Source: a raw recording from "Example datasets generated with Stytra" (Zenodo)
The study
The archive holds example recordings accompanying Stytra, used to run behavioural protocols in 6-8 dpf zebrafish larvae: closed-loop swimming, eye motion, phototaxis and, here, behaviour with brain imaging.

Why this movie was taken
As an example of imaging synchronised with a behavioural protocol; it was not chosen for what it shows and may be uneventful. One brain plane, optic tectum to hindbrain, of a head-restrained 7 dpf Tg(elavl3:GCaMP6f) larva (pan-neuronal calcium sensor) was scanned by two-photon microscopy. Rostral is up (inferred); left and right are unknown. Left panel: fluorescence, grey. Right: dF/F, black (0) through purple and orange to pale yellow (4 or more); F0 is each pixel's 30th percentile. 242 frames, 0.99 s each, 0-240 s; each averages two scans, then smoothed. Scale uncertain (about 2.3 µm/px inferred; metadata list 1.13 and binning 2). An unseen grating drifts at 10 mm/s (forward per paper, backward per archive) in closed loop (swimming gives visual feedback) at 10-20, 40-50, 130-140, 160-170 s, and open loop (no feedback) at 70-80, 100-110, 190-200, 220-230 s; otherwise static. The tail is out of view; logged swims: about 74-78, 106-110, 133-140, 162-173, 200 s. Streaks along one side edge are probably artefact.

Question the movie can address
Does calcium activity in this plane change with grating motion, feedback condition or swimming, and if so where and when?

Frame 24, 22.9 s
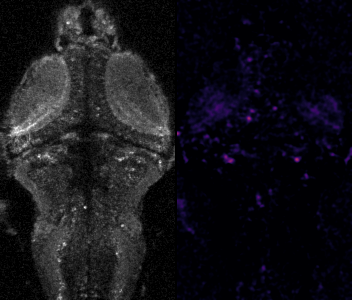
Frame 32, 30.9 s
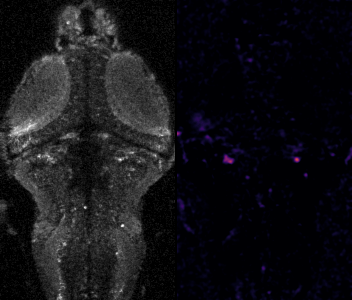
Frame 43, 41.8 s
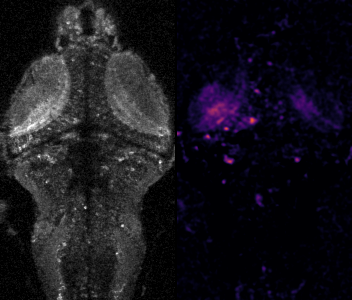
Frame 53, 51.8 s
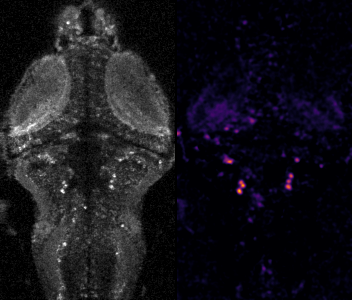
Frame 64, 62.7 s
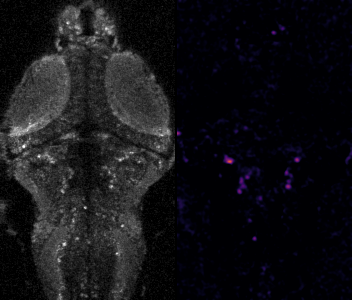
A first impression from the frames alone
Bilateral anterior hindbrain cells stay active for over 15 s after drift without a logged swim, and later lead the swim columns. Seen: a few matching cells on each side rise late in the second drift (clear at 47.8 s, bright at 51.8 s). They remain visible at 62.7 s and faintly at 67.7 s, under a static grating with no logged swim. The same location lights up in the four long swims, starting about 1-2 s before the medial columns according to the notes. Known: GCaMP6f decay is far shorter than this tail. Inference: these cells may hold accumulated motion drive, a readiness-to-swim state or arousal rather than a motor command. Against a simple motion integrator, they were quiet in the first and last drifts. Noradrenergic, reticular or eye-position-related cells are all possible.

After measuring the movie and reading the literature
A few hindbrain cells rise before swimming starts
In one larval zebrafish, three cells in the front hindbrain brightened about 1-4 s before swim-locked neighbours in each of five swims, and also brightened strongly once when no swim was logged, then faded slowly; what they signal was not tested.

What is missing comes first. There is no second movie, tail trace, eye record, cell marker, depth or perturbation, so the function of these cells is untested.

Larval fish shown a drifting grating usually wait before swimming. In this one recording, five anterior hindbrain cells, two on one side and three on the other, rose during the second drift and faded under the following static grating. No swim was logged. Medial swim columns and three of five swim-locked neighbours stayed silent, although these sets responded to a short swim later; two neighbours showed weak signals of 0.7 and 1.0 dF/F, so a small unlogged movement is possible.

The first reader treated the location as one group. It is a mixture. The brightest cells in swimming have no tail in the second drift. The lead belongs mainly to three other cells: they precede the median swim-locked neighbour by 1.2-3.7 s in 15 of 15 cell-swims at a 25% threshold, without registration. A fourth leads in four of five; a fifth does not consistently lead; a sixth shows no scorable swim response. A search of 268 hindbrain peaks that ignored the second drift found seven with a consistent lead, including all three, and only these three had a strong second-drift response. This guards against picking, but leads are one to four frames.

The long tail is less secure. These cells decay more slowly than swim-locked neighbours (10-15 s against about 5 s), but 8 to 14 of 36 column cells decay as slowly after swims. With an assumed 8-10 s decay, little activity need remain after 55 s. The same three cells decay faster after the fourth swim (6.8-8.0 s) than after the second drift (10.3-18.0 s), and hardly decay after the third swim. Prolonged activity is therefore likely, with its duration after the second drift uncertain.

Meaning is inferred. A leaky motion integral explains 27% of variance, against 82% in tectum, and drifts one and eight evoked no comparable rise. A fixed swim threshold fails, because the largest response came without a swim. Ramp and swim agree in seven of eight drifts, but not significantly (p = 0.11, my calculation). A preparatory or state-gated drive fits best, at about even odds; arousal and eye-related cells remain open.

The Stytra paper maps only grating and vigor correlations. The nearest opened work already reports preparatory cells ramping about 3 s before motion-evoked swims, and related work maps optic-flow integrators. What may be left as new is the paired, intermixed position and a single strong response without a swim. This is a small new example of a known kind.

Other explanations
1. Plain leaky motion integration (about 5%): grating integral explains 27% of variance at its best time constant (20 s; constants to 30 s tested), 35% with swimming added; tectum 82%; swim-only cells 92% from swimming alone. Drifts 1 and 8 evoked no comparable rise.
2. Arousal or noradrenergic cells, including locus coeruleus (about 20%): few bilateral rostral cells and slow dynamics fit; identity and depth unknown.
3. Eye-related activity (about 14%): eyes not recorded. In-phase sides argue against conjugate position, not against vergence or mixed saccade cells.
4. Unlogged small tail, fin or struggle movement (about 6%): the columns and three of five swim-only cells were silent, but two swim-only cells reached 0.7 and 1.0, so small movements are not excluded.
5. Indicator, sampling or image artefact as the whole account (about 5%): the lead survives without registration and at two thresholds. Motion and neuropil do not explain it. Slow calcium clearance could explain much of the tail, but not the pre-swim lead.

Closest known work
Nearest: PMC12889612 (opened in passages; 2026 preprint). Motor-preparatory cells, especially in ventral mid- and hindbrain, ramp about 3 s before motion-evoked swims, and motion integration depends on internal state. Same: lead of similar length, state dependence. Left as new: only the place (a paired rostral row intermixed with swim-locked cells) and one strong response in a drift without a swim; the passages read do not describe these.
PMC8602262 (opened in passages; Portugues laboratory): optic-flow time constants averaging 2.1 s, longer in dorsal raphe with surrounding reticular formation, pretectum and thalamus; model of drive to a swim threshold. Differs: shorter constants, sensory ROIs, trial averages.
PMC12963418 (opened in passages): motion integrators in anterior hindbrain; directional, trial-averaged.
PMC10545542 (opened in passages): mesencephalic locomotor region at isthmus/r1, medial and dorsal to locus coeruleus, motor-correlated in optomotor response; no preparation in passages read.
PMC8260785 (opened in passages): pre-saccadic ramp cells, the eye rival.
PMC4436576 (opened in passages): behaviour only; swim latency fits a Poisson process better than integrate-and-fire.
PMC6134141 (opened in passages): stimulus, swim and mixed hindbrain clusters.
PMC9998047 (opened in passages): control models.
PMC7295007 (Bahl and Engert, id from memory): not in the open collection. Dragomir et al. and Mu et al.: recalled, unread.

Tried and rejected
Could processing have made it? Pairs of scans are averaged to 0.99 s, so leads are about one to four samples and exact timing is unknown. There is no temporal smoothing beyond this in the description; 0.5 px spatial blur cannot create a lead. The excerpt is one plane, so axial movement is not fully excluded, and swimming shifts the image up to 0.6 px, though drift 2 does not. Registration does not create the lead. The dF/F percentile baseline was not used. My five cells were chosen on activity at 48-59 s, so amplitude and tail there are selected; the unselected search removes this bias for the lead only. Dropped from my first version: that all five cells lead, that half of the tail is indicator decay (never measured), and that swim-locked cells fully exclude small movements. Early-baseline fits gave 4.1-5.8 s for the three cells after swim 4, biased short by falling baselines; the late floor gives 6.8-8.0 s. A census at other epochs was spoiled by baseline drift. Swim-only decay fits at 51-66 s are meaningless, as there was almost no signal.

